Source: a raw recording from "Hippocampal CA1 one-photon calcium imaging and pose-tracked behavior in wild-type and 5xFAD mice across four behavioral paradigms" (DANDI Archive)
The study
The authors image dorsal hippocampal CA1 in freely moving mice in open fields (plain, floor-patterned or with objects) and a contextual fear task; some paradigms include 5xFAD mice and MK-801. The collection is for asking how CA1 cells represent place, movement, objects and context.

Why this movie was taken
It is one of 201 sessions, not chosen for its content. Wild-type male mouse H23, 7 months, explores a 44 x 44 cm arena with four fixed objects, day 2 of 4. GCaMP6s (AAV, CAG promoter) brightens as calcium rises; one-photon miniscope through a GRIN lens. Left: fluorescence, fixed contrast. Right: dF/F above each pixel's 30th percentile, diffuse background removed, black 0 to white +30.9%; field-wide changes show only on the left. The clip is 59.52 s from 282 s into the session: 169 frames, each averaging 7 raw frames (about 0.35 s), so fast events blur. Pixels 2.12 µm. Authors' motion correction; no bleaching correction stated; lossy compression leaves blocky texture. Video scoring: rearing in bouts between 1.1 and 22.2 s and at 52.3-52.8 s; fastest at about 28-32 s; mostly about 1 cm/s from 34 to 58 s; in a corner 40.8-59.1 s; at object 4 58.2-59.1 s.

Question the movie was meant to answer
Which CA1 cells show calcium changes, when and where, and do they relate to the mouse's place, movement, rearing or object contact?

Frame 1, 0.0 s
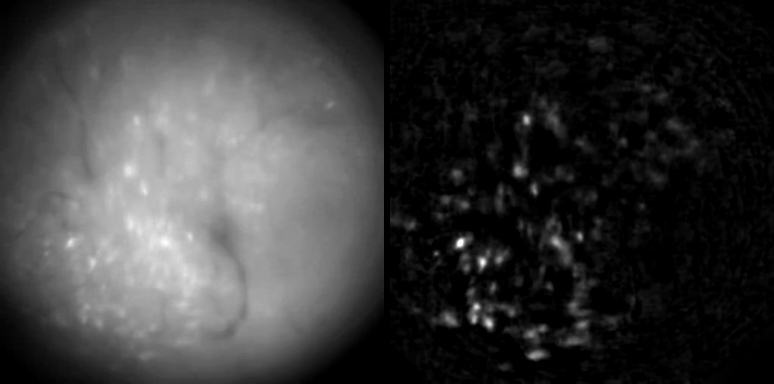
A scattered minority of CA1 cells is already holding raised calcium as the clip opens. CA1 pyramidal cells sit in a thin sheet and take input from CA3 and entorhinal cortex. When one fires a burst, calcium enters through voltage-gated channels and binds GCaMP6s, which brightens quickly and fades more slowly, over a second or more, so each glow reports recent spiking rather than single spikes. In other recordings, many of these cells are place cells that fire in one part of an arena, while local inhibition keeps most neighbours silent. The CAG promoter is not specific to pyramidal cells, so some of these cells could be interneurons.

The strongest dF/F comes from about half a dozen compact, soma-sized spots in the densely labelled patch beside the curved blood vessel, with a few weaker cells beyond it. Tissue on the vessel's far side is nearly quiet, perhaps because fewer cells there are labelled or in focus. Several cells bright in raw fluorescence have little dF/F, so they probably carry high resting signal. The streak along the vessel may be residual motion or blood-volume change rather than firing.

The test is whether particular cells switch on with place, running, rearing or object contact; one frame cannot show that.

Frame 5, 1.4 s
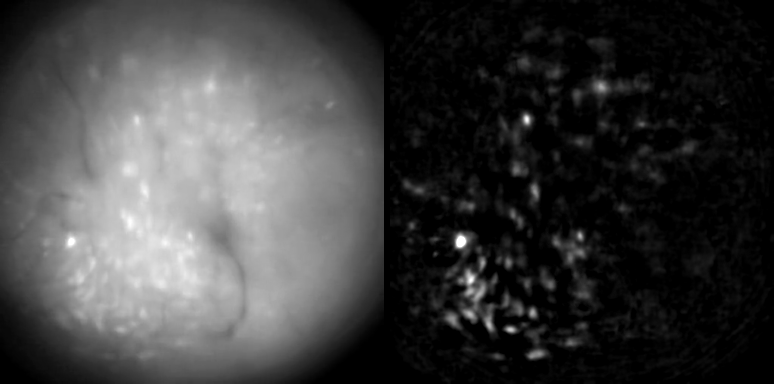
One CA1 cell on the outer edge of the dense patch, away from the curved vessel, fires a sustained burst. Its already raised calcium climbs over about 0.7 s, then holds at or above the top of the dF/F scale; in raw fluorescence it peaks at about 0.7 s and eases only slightly by 1.4 s. GCaMP6s sums closely spaced spikes, so a climb followed by a hold suggests continued firing rather than one brief burst. A second cell, toward the far end of the field, brightens by 0.7 s and stays on, while a neighbour of the first in the patch dims. The active set is therefore changing cell by cell.

Both rises precede the first scored rear (1.1–2.3 s), so rearing itself probably did not start them; place or preparation for the movement remain possible. Many slanted streaks fill the patch at 1.4 s, inside that rear. The vessels stay in register to within about 1 µm, so a sideways tissue shift is an unlikely cause, and many cells and processes may be starting to fire together. Raw fluorescence also rises by about 7% beyond the vessel, however, so neuropil or a change of depth as the body lifts could contribute.

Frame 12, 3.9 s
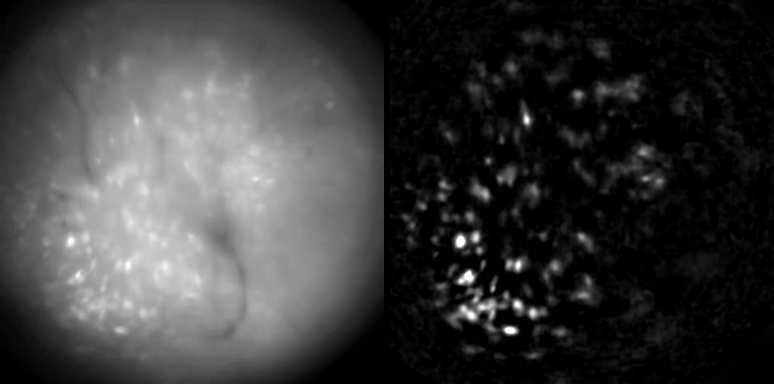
More CA1 cells are now firing, and they join at different times. In the dense patch, a pair of neighbouring cells brightens by 2.1 s; one of them stays at the top of the scale to 3.9 s while the other slowly weakens. Just inside the long-lit edge cell, a compact cell is bright by 1.8 s and almost gone by 3.9 s. Another cell is bright by 2.8 s and starts to ease by 3.9 s in raw fluorescence, while one at the patch's outermost edge climbs from about 3.2 s and stays high. Staggered rises and decays at fixed sites fit separate spike bursts, each leaving a slow GCaMP6s tail, better than one shared movement. The sustained cell stays above the scale throughout, so it is probably still firing repeatedly.

A looser cluster beyond the vessel's upper end also brightens from about 2.1 s, but its blurred outline suggests out-of-focus cells or neuropil.

Much of this recruitment falls in two scored rears (1.1–2.3 and 2.8–3.6 s). The slanted streaks of 1.4 s have become compact cell bodies, as firing somata would, but raw cell outlines sharpen steadily over the same seconds, so a focus change may add to the apparent recruitment. Rearing could drive either.

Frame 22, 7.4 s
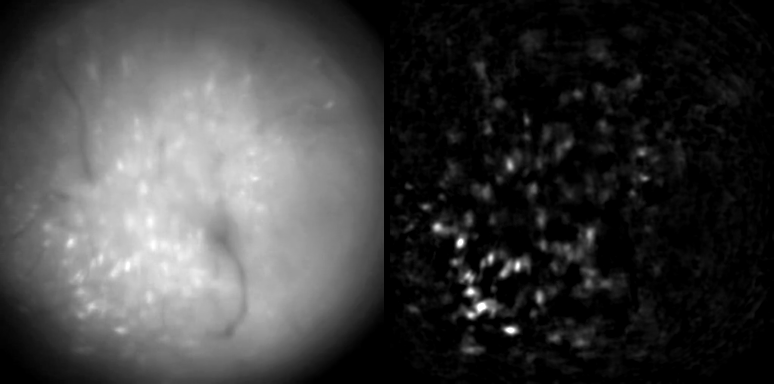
CA1 activity peaks at about 4.3–4.6 s, early in a scored rear (4.1–5.4 s), then falls to less than half its bright area by 6.7 s. Outside the dense patch, one compact cell brightens by 4.6 s as a second, already lit since about 2.1 s, brightens again; both fade over the next 2–3 s, as expected for short bursts followed by slow GCaMP6s decay. A tight cluster in the patch also peaks near 4.3–4.6 s and then dims, while the brighter cell of the deep pair dips at 5.0 s and recovers to a second maximum at about 6.4 s. These different peak times argue against one shared signal. The cell at the patch's outermost edge stays near the top of the scale, suggesting repeated firing or a long plateau.

The loose, blurred cluster beyond the vessel fades by 6.7 s. At 7.4 s, other cells light up as raw fluorescence brightens broadly and side vessels sharpen. No rear is scored then, but the mouse is moving at about 11 cm/s, so running-related neuropil activity or a focus shift may contribute. One rear cannot show whether rearing or place drove the earlier peak.

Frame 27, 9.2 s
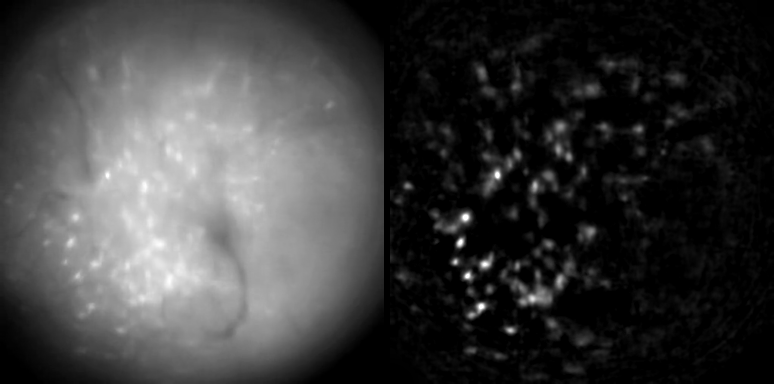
CA1 activity is passing to new cells while some earlier ones fall quiet. Near the lower end of the straight side vessel, one compact cell starts to brighten at 8.1 s, is bright by 8.5 s and holds to 9.2 s. A second, just beyond the upper edge of the dense patch, switches on between 8.5 and 8.9 s and is brighter still at 9.2 s. Both also stand out in raw fluorescence even as the broad background glow recedes, so they are probably local bursts with fast calcium entry rather than part of that glow.

The pair deep in the patch fades over about a second, and the long-active cell at its outermost edge finally dims, consistent with firing slowing or stopping while GCaMP6s unbinds calcium. Several neighbours along that edge stay high.

A blurred arc grows beside the curved vessel from 7.8 s, changing shape as it brightens; overlapping out-of-focus cells, neuropil or a focus shift could produce it. Both clear onsets fall within a scored rear (8.0–8.9 s), so rearing is a possible trigger, but they are staggered within it and the mouse is also moving along the wall.

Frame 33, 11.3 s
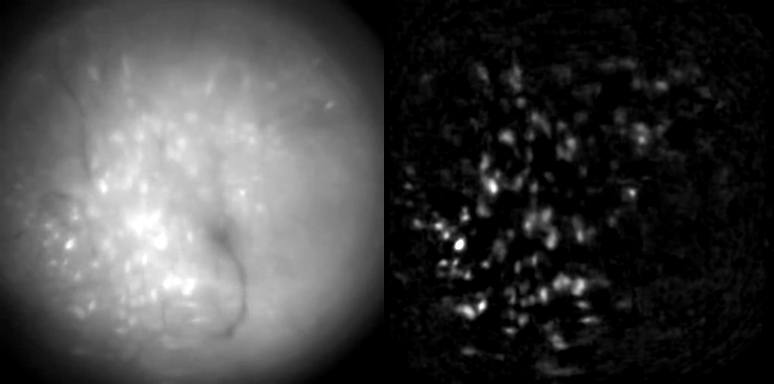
CA1 first quietens, then a second wave of activity builds within about 0.7 s, as the mouse rears in a corner (scored 10.7–11.3 s). The cell by the straight side vessel fades from 9.2 to 10.3 s, and the one above the dense patch dims after 9.9 s. Both declines fit finished bursts, with calcium being cleared and GCaMP6s slowly releasing it. Against this decline, the outer-edge cell that has been lit since the clip opened is still at the top of the scale and strengthens in raw fluorescence to 11.3 s, so it is probably still firing. A smaller neighbour brightens at 9.9 s, then weakens.

From 11.0 s, a compact cell beyond the vessel's upper end switches on and stays lit, a good candidate for a new burst. Near the side vessel, a cell about 25 µm from the earlier one is bright by 11.3 s; the earlier cell keeps fading, so this is a different cell. Broader patches also brighten in the middle of the dense region and beside the curved vessel, along with the raw background across the whole field. They may mix many cells firing, neuropil input and a change of depth or focus during the rear.

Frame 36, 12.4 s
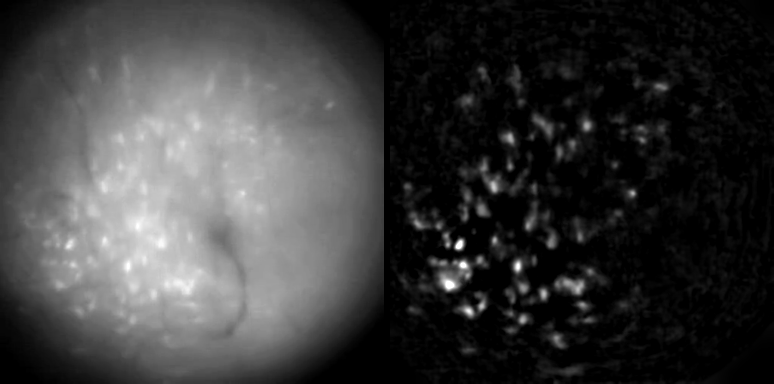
A local group of CA1 cells fires almost together near the outer edge of the dense patch, while much of the second wave subsides. The group begins to glow faintly at 12.0 s and jumps by 12.4 s, with two compact bright spots set in a rounded haze several cells wide. It also brightens in raw fluorescence as the broad background falls, so a field-wide signal is an unlikely cause. The spots are probably bursting cell bodies; the haze could be their processes, neuropil or out-of-focus neighbours. Shared input might recruit them together, but 0.35 s averaging cannot show true synchrony.

Deeper in the patch, a compact cell also rises sharply by 12.4 s, at the site of the deep pair that was bright from 2 to 7 s, so this is probably a second burst of the same cell. Another near the patch's upper edge strengthens from 12.0 s. The long-lit outer-edge cell remains near the top of the scale, consistent with continued firing. The blurred cluster beyond the vessel fades with the background, supporting a neuropil or focus contribution there. The group's onset falls between scored rears (10.7–11.3 and 13.1–14.5 s) while the mouse stays in one corner, so a rear in progress is not needed to start it.

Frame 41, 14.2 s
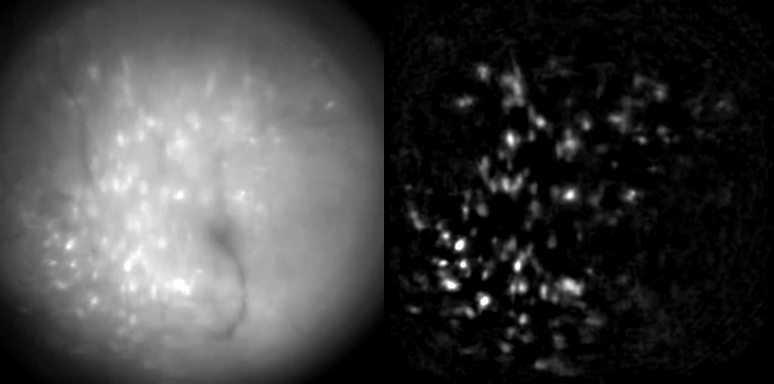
The outer-edge group finishes its shared burst while firing spreads to cells elsewhere in CA1. Its glow is strongest at about 12.8–13.1 s; the surrounding haze then shrinks within about 0.7 s, leaving separate compact cells that dim more slowly. The somata probably hold a larger calcium load, or keep firing a little, while the haze reflects briefer neuropil or out-of-focus activity. The deeper cell that rose with the group is still bright at 14.2 s.

Recruitment elsewhere is staggered. One cell toward the upper part of the patch, lit since about 11.7 s, strengthens at 13.1 s and is still bright at 14.2 s. Another, above the curved vessel's upper end, is faint at 13.5 s and climbs over two frames to a compact peak, also clear in raw fluorescence, so it is a strong candidate for a new burst. A cell below the outer-edge group switches on at about 13.8 s. The long-lit edge cell stays high. By 14.2 s the bright area nearly matches the peak at 4.3 s, and again the mouse is in a scored rear (13.1–14.5 s), this time in a corner. Rearing may therefore favour recruitment, though the field-wide raw glow rises too and could carry part of it.

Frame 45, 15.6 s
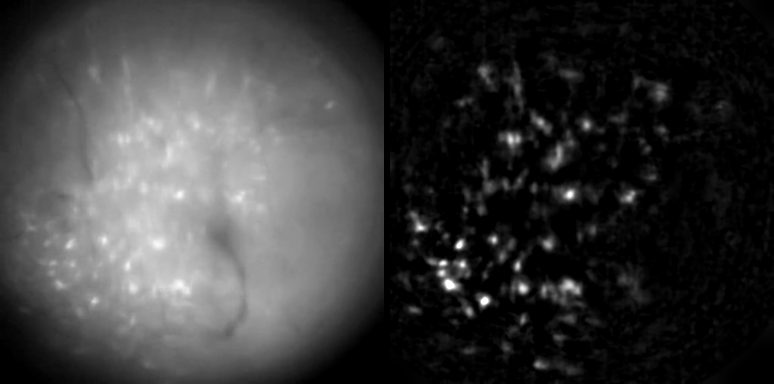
CA1 firing is turning over again: a few cells start new bursts while much of the patch declines. Within the outer-edge group, a compact cell beside the brightest neighbour switches on at 14.5 s and that neighbour strengthens through 15.2 s. Also by 14.9 s, a cell between this group and the patch interior, faint at 14.5 s, becomes bright, and one in the upper patch gains a bright companion. All remain visible at 15.6 s, suggesting repeated spikes or slow GCaMP6s decay. The broad raw glow recedes from 14.5 s, so it cannot explain these rises.

The cell above the curved vessel's upper end holds its signal, and the long-lit edge cell still stays high. In contrast, a chain of cells across the mid-patch and one deeper cell dim gradually, as expected when firing stops and calcium is cleared. A curved streak emerging at 15.6 s beside a fading cluster may be overlapping cells or a process. The wider decline follows the end of the rear (14.5 s) and the scored move from corner to centre zone (14.6 s); posture, place and the falling raw glow change together here and cannot be separated.

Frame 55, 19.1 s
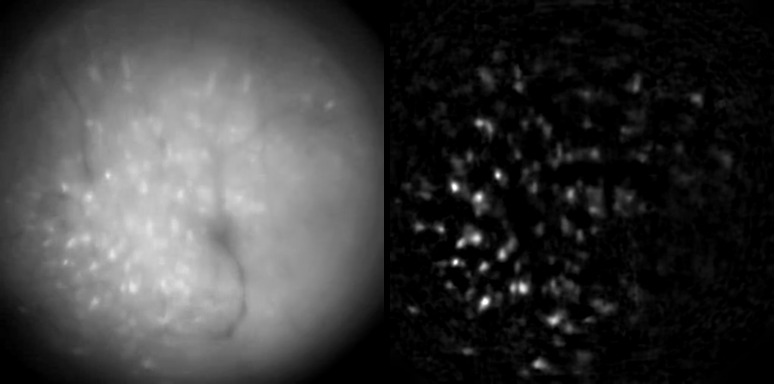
Firing passes through neighbouring CA1 cells around the lower end of the straight side vessel. One cell just below it rises from 15.9 s and is strong by 16.7 s, a second on its inner side follows by 17.4 s, and a third on its outer side switches on by 18.4 s. Each is compact and clear in raw fluorescence, so separate bursts are likely. The mouse is scored passing from the centre zone to a corner at about 17.1 s and to the wall by 18.6 s, so it could be crossing successive place fields. Neighbours firing in turn would then be chance: other work finds nearby CA1 place cells no more alike in field position than distant ones (PMC12933062). The inner cell sits where one fired at 8.1–9.9 s, and both bursts begin in scored rears (8.0–8.9 and 17.3–18.3 s), but the rears between them did not excite it.

A deeper patch cell is also at full scale by 16.3 s, holds for nearly 2 s, then fades gradually as calcium is cleared. The outer-edge group's brightest cell declines from about 16.7 s. The long-lit edge cell, above the scale until 17.4 s, starts at last to fade, so its firing is probably slowing after some 17 s.

The cell above the curved vessel weakens from 17.4 s. Upper-patch outlines soften and a dark band develops there by 18.1 s, so tissue tilt or defocus may exaggerate the local quieting.

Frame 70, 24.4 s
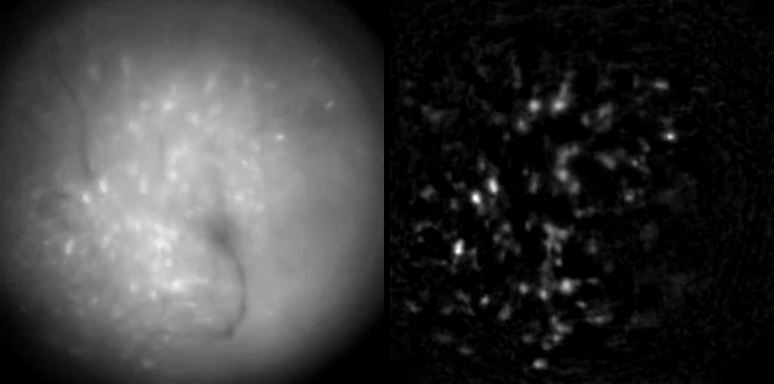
CA1 recruits new cells during and just after a short rear in a corner (21.7–22.2 s). Near the outer edge, the long-lit cell has dimmed steadily to about 21.3 s; at 22.0 s a touching neighbour and another close by switch on, and the touching one holds to 24.4 s. The clearest new case is an isolated cell beyond the curved vessel's upper end. It is dark at 22.0 s, bright by 22.7 s in both raw fluorescence and dF/F and still lit at 24.4 s, suggesting repeated spikes or slow GCaMP6s decay. Its onset within a frame or two of the rear's end fits a change of posture or place, and cannot show that it fires independently of rearing.

Earlier, a small group beside the vessel's upper end peaks near 19.8 s, then fades. By the side vessel, one cell active at 19.1 s falls silent and brightens weakly again at the same site by 24.1 s, nearly 2 s after the rear, probably a second burst; a neighbour, visible from 22.7 s, also strengthens.

The blurred branching signal near the curved vessel from 22.7 s, and the raw glow around it, may mix neuropil, out-of-focus cells and a focus change as the mouse comes down.

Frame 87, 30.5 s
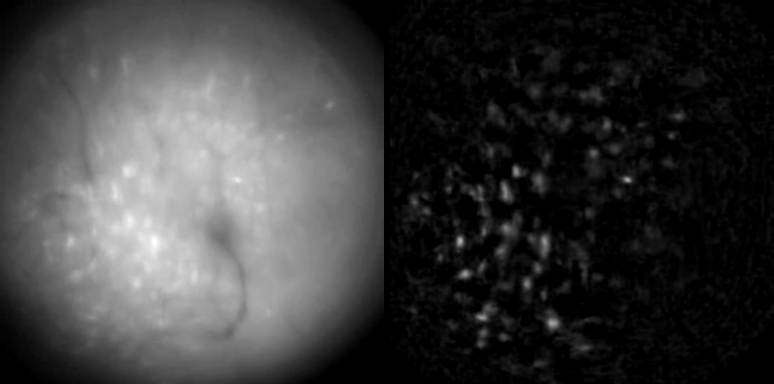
CA1 changes its active set as the mouse speeds up, and overall activity thins out instead of surging: the bright area falls about fourfold from 24.4 to 30 s. The bright cells in the upper patch and the pair below the side vessel weaken over several seconds. On that vessel's outer side, two compact cells light by 26.6 s, then fade. Inside it, another rises by 27.6 s, peaks around 28.3–29.4 s, then falls; its clear raw signal suggests a burst.

The isolated cell beyond the curved vessel's upper end holds until about 28.0 s, probably through repeated spiking, then dims. A different compact cell, closer to that vessel, is faint at 28.3 s, peaks at 29.1 s and is fading by 30.5 s. This handover comes as the mouse leaves a corner for the centre zone at about 29 s, at roughly 8 cm/s and before its fastest running (about 15 cm/s, 30–32 s). That is expected if it crosses different place fields, but one pass cannot separate place from speed.

By 30.5 s, weaker, elongated signals fill the mid-patch; neuropil or defocus during running may contribute, as may the blurred cluster near the side vessel at 28.3–29.4 s.

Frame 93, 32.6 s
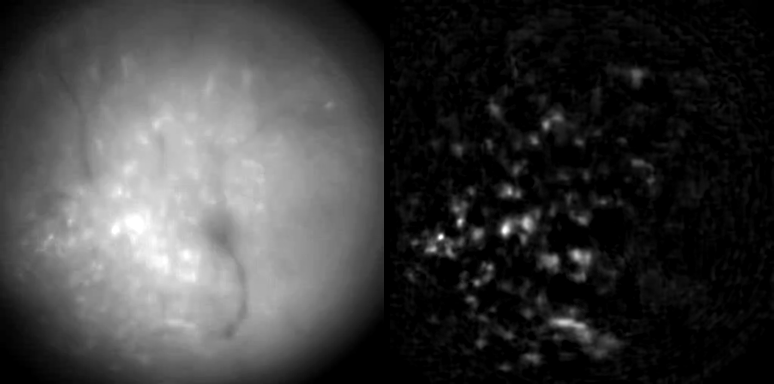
CA1 firing first wanes to its sparsest so far, then switches abruptly to new sites as the fastest running ends at about 32 s. The compact cell near the curved vessel's upper end is nearly dark by 31.9 s, so its burst is over. Along the patch's lower outer side, two cells brighten between already active neighbours by 31.2 s, hold for about a second, then fade, as brief bursts would.

The bright area then grows about sevenfold between 31.9 and 32.6 s. From 32.2 s, a mid-patch cell rises sharply and a neighbour joins by 32.6 s; both coincide with a strong raw brightening. A tight cluster at the outer edge also lights up, blurred patches appear beside the vessel, and a compact cell near its lower end gives way to a streak several cell widths long.

This is the sharpest change of cell pattern so far, yet the vessels stay in place and the tissue beyond the curved vessel does not brighten. A sideways shift or field-wide glow therefore cannot explain it; a tilt or depth change confined to the patch still could. The mouse is scored moving from the centre zone to the wall at 31.6 s while slowing, so a new place or speed could recruit a new set of cells, including neuropil input to them.

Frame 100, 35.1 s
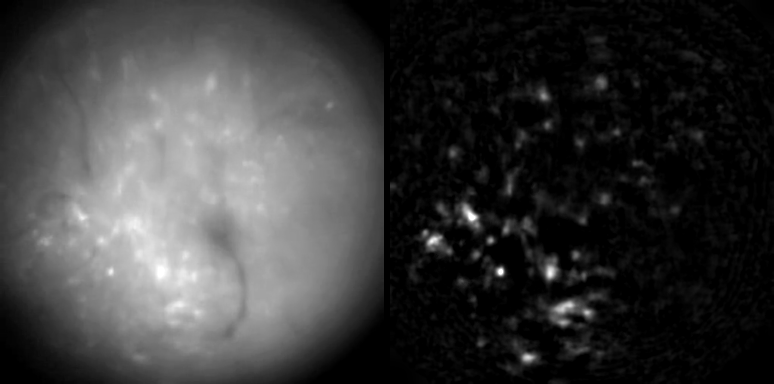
CA1 hands its activity to a smaller set of cells as the mouse slows to about 1 cm/s. The mid-patch pair recruited at 32.2–32.6 s holds to about 33.3 s, then fades over the next 2 s, as expected for finished bursts with calcium clearing and GCaMP6s releasing it. The raw mid-patch glow recedes too, so some of the decline may be neuropil or defocus.

Against that decline, a compact cell between the outer edge and mid-patch appears faintly at 34.0 s, is bright by 34.4 s and still climbs at 35.1 s. It is sharp in raw fluorescence, making it the clearest new burst. A cell just below the straight side vessel jumps at 34.7 s, and one deeper in the patch strengthens.

The streak near the curved vessel's lower end breaks into a ring of spots, suggesting several cells or processes coming into focus rather than one process. Slowing or a new place could select this set; neither is separable here.

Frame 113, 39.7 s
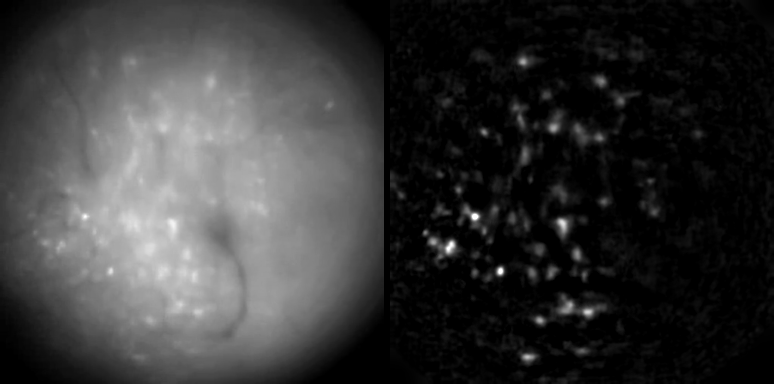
CA1 keeps turning over while the mouse moves at only about 1 cm/s, so fast running is not needed to recruit new cells. The cell that began firing at 34.0 s stays near the top of the scale throughout, probably through repeated spiking; lingering within one place field could produce this. The cell below the straight vessel is almost as persistent, dipping at about 38.3 s and recovering by 39.0 s, as a second burst would. In contrast, the outer neighbour of the first is dark at 35.8 s, bright in both signals by 36.5 s, then fades over about 3 s, the clearest short burst so far with slow calcium clearance and GCaMP6s decay. The deeper patch cell also declines from 35.8 s.

New cells appear by 37.6 s beside the straight vessel and near the curved vessel's upper end. The latter is still strong at 39.7 s, while the former weakens. The outer-edge group quietens, then a compact site lights at 39.3 s, slightly displaced and so possibly a different cell.

The raw glow recedes and many small outlines sharpen around 37.6 s, so a focus shift probably adds to the fainter recruits.

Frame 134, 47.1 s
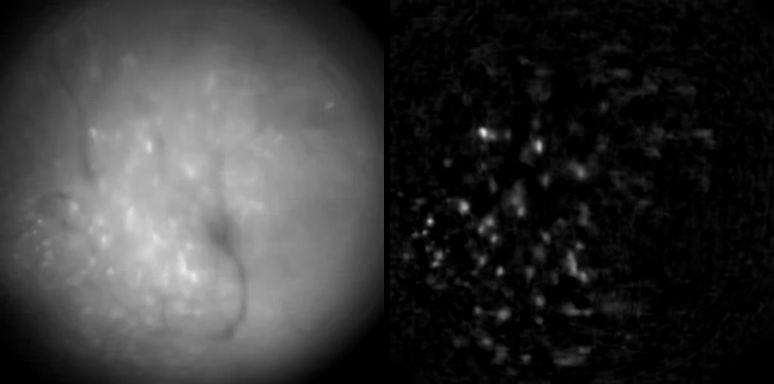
CA1 shifts to a new, weaker set of cells after the mouse enters a corner at 40.8 s. The cell that began firing at 34.0 s stays at the top of the scale to 44.3 s, some 10 s in all, then fades until it is faint at 47.1 s. That slow fall suggests dwindling spikes plus slow GCaMP6s decay. Its firing outlasts corner entry, so arrival alone did not stop it. Its neighbour toward the outer edge has gone by 43.2 s and brightens again more weakly at 43.9 s. The bright mid-patch cell weakens from about 43.6 s.

The strongest new burst comes from a compact outer-edge cell that reaches the top of the scale at 43.6 s, holds for about a second and then fades. On the inner side of the straight vessel, the cell first seen at 37.6 s fires again by 43.2 s, dips at 46.1 s and recovers at 46.8 s, when another lights in the upper patch. All are clear in raw fluorescence.

Almost every cell dims together at about 46.1–46.4 s, when the bright area is as small as during the run and raw outlines are at their softest. That fits defocus or a shared lull. Tiny outer-edge points sharpen from 44.6 s, so focus probably changed there too. Place or low speed could select this set.

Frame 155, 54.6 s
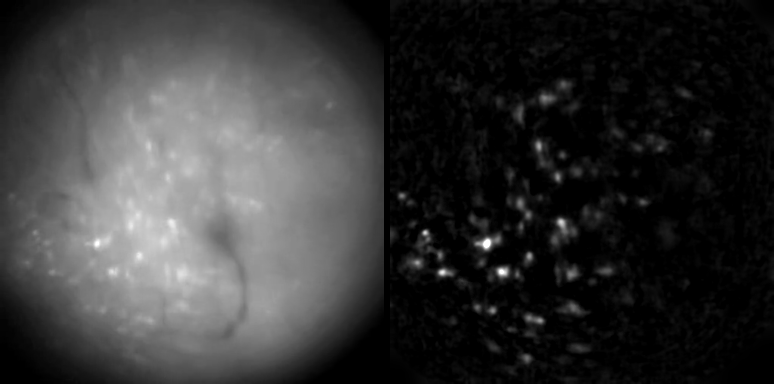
CA1 keeps drawing in new cells while the mouse stays in one corner at about 1 cm/s, so neither travel across the arena nor running is needed for turnover. An adjacent pair in the outer half of the dense patch is bright at 48.2 s and much weaker by 49.6 s, as brief bursts with GCaMP6s decay would be, while the cell beside the straight vessel fades. The active set is sparser at 51.0 s.

By 51.4–52.1 s two deeper patch cells, a short chain in the upper patch and an outer-edge cell have risen, just before the scored rear at 52.3–52.8 s. In other work, some CA1 cells become active before exploratory behaviour starts at particular places (PMC11018604), so preparation is possible, but one rear cannot test it. A further cell nearer the outer edge starts within the rear itself, at 52.4–52.8 s, and becomes one of the two brightest. The other, from 53.5 s, lies at the site that fired from 34 to 44 s, so that cell is probably firing again in the same corner.

The outer-edge cell gains a wide haze at 53.1 s. This resembles the shared burst near 12.4 s but lies about 90 µm away, so it involves other cells; neuropil or nearby out-of-focus cells probably contribute. It and the deeper pair are fading by 54.6 s. Attention, head direction or internally generated sequences could drive this local turnover.

